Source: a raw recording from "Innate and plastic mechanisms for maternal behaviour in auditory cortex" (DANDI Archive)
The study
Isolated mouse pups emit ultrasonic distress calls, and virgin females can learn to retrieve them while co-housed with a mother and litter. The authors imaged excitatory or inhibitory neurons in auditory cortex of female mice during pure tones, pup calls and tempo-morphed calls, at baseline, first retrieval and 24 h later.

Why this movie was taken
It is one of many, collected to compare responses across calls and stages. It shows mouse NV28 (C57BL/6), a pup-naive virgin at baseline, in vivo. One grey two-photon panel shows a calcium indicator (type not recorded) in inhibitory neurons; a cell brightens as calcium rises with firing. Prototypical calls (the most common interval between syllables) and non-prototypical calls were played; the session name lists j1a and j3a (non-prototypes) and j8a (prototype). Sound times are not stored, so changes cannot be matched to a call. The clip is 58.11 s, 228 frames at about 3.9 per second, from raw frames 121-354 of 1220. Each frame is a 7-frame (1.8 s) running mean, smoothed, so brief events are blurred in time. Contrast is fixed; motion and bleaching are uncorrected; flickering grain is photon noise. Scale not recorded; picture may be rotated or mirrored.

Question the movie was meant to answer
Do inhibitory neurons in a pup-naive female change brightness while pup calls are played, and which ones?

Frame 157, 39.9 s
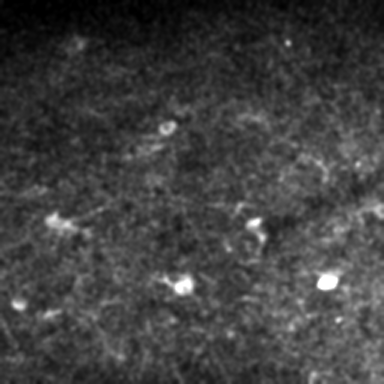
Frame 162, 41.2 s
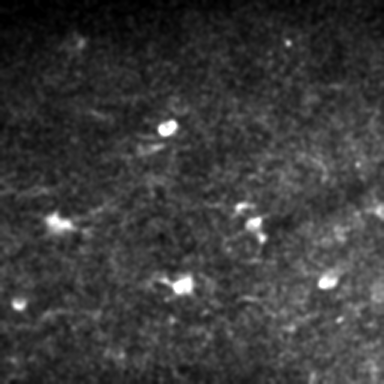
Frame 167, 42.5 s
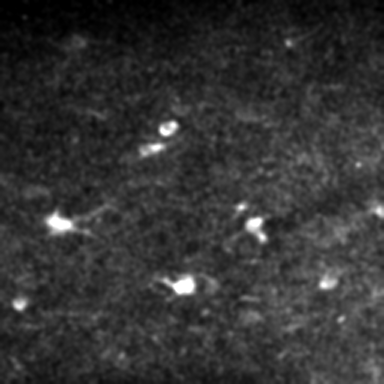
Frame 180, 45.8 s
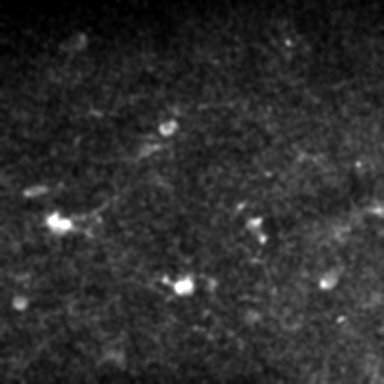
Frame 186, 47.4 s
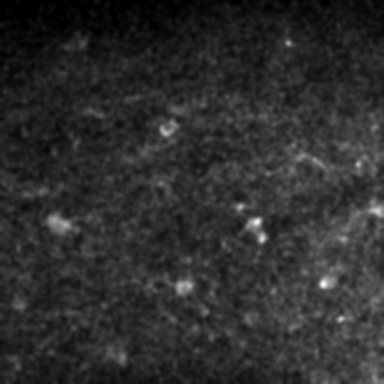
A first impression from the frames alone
An opposing group: some interneuron structures dim while the main ensemble is loaded and return when it stops. Seen: the curved dendrite and triangular soma are clear at 38.1-38.7 s, faint from about 42.5 to 44.8 s when the main somata are brightest, and visible again at 47.4-48.1 s just after those somata fall. The diffuse signal follows a similar course, peaking near 39.9 s and looking darker at 43.0-44.8 s. The notes record the individual falls but not this joint dip and rebound. Inference: one set of interneurons may suppress another. Inhibition between interneuron classes is established in cortex, but cell types are unknown here. Withdrawal of a drive that had favoured the neuropil would also fit. A small depth shift during the episode is the main non-biological alternative, because some small bright points also look dimmer then.

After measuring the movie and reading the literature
No reliable opposing interneuron group in this movie
One thin dendrite fades while the main inhibitory cells are brightest, but it fades about as far at other times, and it, the edge cell and the diffuse signal dipped and recovered together in only 1 of 6 cell-group events, no more than chance predicts.

First, the tests that the claim needs. A joint dip above chance: run, and it came out against. Depth correction, cell typing and silencing of the ensemble: could not be run. So the mechanism is untested.

The claim is that a curved dendrite, a triangular soma at the right edge and diffuse neuropil dim together while the main interneuron ensemble is active and then return, as if one interneuron set suppressed another.

A small part is in the pixels. The curved dendrite falls from 212 to 119 and recovers to 165 (frames). The soma is lower on average (410, 311, 395), but collapses to 261 at 40.0 s, returns to 392 at 42.3 s, with the ensemble near its maximum, and falls again by 43.8 s. Neuropil bumps upward at onset and then stays low (337, 265, 233, 242). The three do not share one dip and rebound.

Over both baseline clips of this mouse, all three dip in 1 of 6 scorable ensemble events (chance mean 0.3, p 0.28), and the main episode is not that one. The dendrite alone dips in 3 of 6 (p 0.27). In the main window 5 of 62 structures dip, against a median of 3.5 and a maximum of 13 elsewhere. Most of the dendrite's anticorrelation (-0.55) reflects opposite slow trends; it is -0.26 (p 0.27) without them, and -0.08 when the episode is also left out.

Evidence against my reading should be plain. A pooled comparison of ensemble-on with ensemble-off frames finds the curved dendrite (p 0.0044) and a left dendrite (p 0.0005) dimmer, uncorrected, while soma (p 0.13) and neuropil (p 0.46) are not. In the second clip opposing structures exceed chance (10 against a 95% null of 3), yet the pattern does not match the first clip (r 0.02). Other movies show no excess: 0 of 44, 1 of 49 and 0 of 46 structures.

Depth movement is not favoured: the bright points do not dim together and there is no there-and-back image change, although one point's peak falls about 8%. It is not excluded, and thin dendrites are where it would act (PMC7318612). The running mean could align separate fluctuations but would not make the dip itself.

The best reading is largely independent activity whose trough coincided with a large episode. What is left is a hint about 2 thin dendrites in one mouse. Opposed interneuron classes are already known from typed cells (PMC7591255). The source paper could not be opened, and its record does not mention this.

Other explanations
1. Passing neuropil-wide drive that ends as the ensemble plateaus; about 0.15. For: neuropil peaks at 40.0 s before the plateau, thin dendrites follow neuropil (r 0.36-0.44), and 810 event 1 starts with high neuropil. Against: neuropil dips in 2 of 6 events (p 0.46); bumps at 10, 15 and 18.6 s lead to no large event.
2. Small depth shift; about 0.10. For: the dimmer structures are thin dendrites, the most depth-sensitive; episode frames resemble each other (154-164 vs 165-178, r 0.74) more than earlier frames (165-178 vs 140-153, 0.63), though neighbouring windows are expected to; pt3 peak is 8% lower. PMC7318612 (opened) shows axial shifts change apparent activity of small structures. Against: the points do not dim together; similarity before-to-during (0.63) is close to before-to-after (0.66), so no there-and-back change. The same similarity measure does fall in 825 during visible frame movement (0.54-0.66 against 0.70-0.84 between most other periods). Weak exclusion: no structural channel, and the bright points' depth extent is unknown.
3. Inhibition of one interneuron set by another; about 0.08. For: pooled dimming of 2 dendrites. Against: the only candidate soma does not follow (p 0.13), no joint excess, and no agreement of opposing structures between clips (r 0.02 over 40 structures; tile map 0.06).
4. Bleaching, saturation, lateral motion: unlikely to give a rebound; decline is present, sampled shifts are within about 0.4 px.

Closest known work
Nearest: PMC7591255 (opened, passages): mouse visual cortex; VIP cells suppressed at high contrast where SST cells respond; VIP-SST mutual antagonism modelled. Same: opposing interneuron activity in calcium imaging. Different: typed cells, known stimuli, somata. Nothing established is left as new here; only an untested hint about 2 thin dendrites.
PMC6557841 (opened, passages): visual cortex; PV and VIP cells highly synchronised, SST split into uncorrelated and strongly coupled subgroups. Same: some interneurons stand outside a synchronous group. Different: uncoupled, not opposed; types known.
PMC7318612 (opened, passages): axial motion correction for VIP boutons; it changed apparent correlation with running. Same: depth risk for small structures. Different: boutons, vessel reference channel.
PMC10499203 (not opened, abstract only): auditory cortex activity on average suppressed in locomotion; behaviour is not recorded here.

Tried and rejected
Raw anticorrelation (curved -0.55, left dendrite -0.57, circular-shift p <0.01): falls to -0.26 and -0.29 (p 0.27, 0.12) after drift removal.
Per-clip on-off test: curved p 0.039 in each clip, left dendrite 0.049 and <0.005, neuropil 0.88 in 811 but <0.005 in 810; pooled values in a check.
Negative tiles: 126 vs null 95% 146 in 811 (p 0.076), 82 vs 19 in 810; maps do not agree (0.06).
Structures r < -0.3: 6 vs 11 in 811, 10 vs 3 in 810; two locations, (88,111) and (374,120), are among the most negative ten in both clips, of which the first is the left dendrite.
Positive controls: the correlation finds ensemble partners (two-lobed 0.79, edge soma 0.78).
In 825 a top soma and an elongated soma dim as the ensemble rises, but frame movement at 32-36 s suffices to explain part of that; the top soma's lasting fall is not explained by this.
Averaging: the 1.8 s running mean blurs onsets and leaves few independent samples, so it could line up separate fluctuations but would not create a 5 s dip; the excerpt (234 of 1220 raw frames) limits events and was chosen by others. Fixed contrast was inverted; the dim structures are not saturated, while ensemble peaks clip.
Could not be run: unaveraged frames, sound times, cell types, structural channel, z reference.

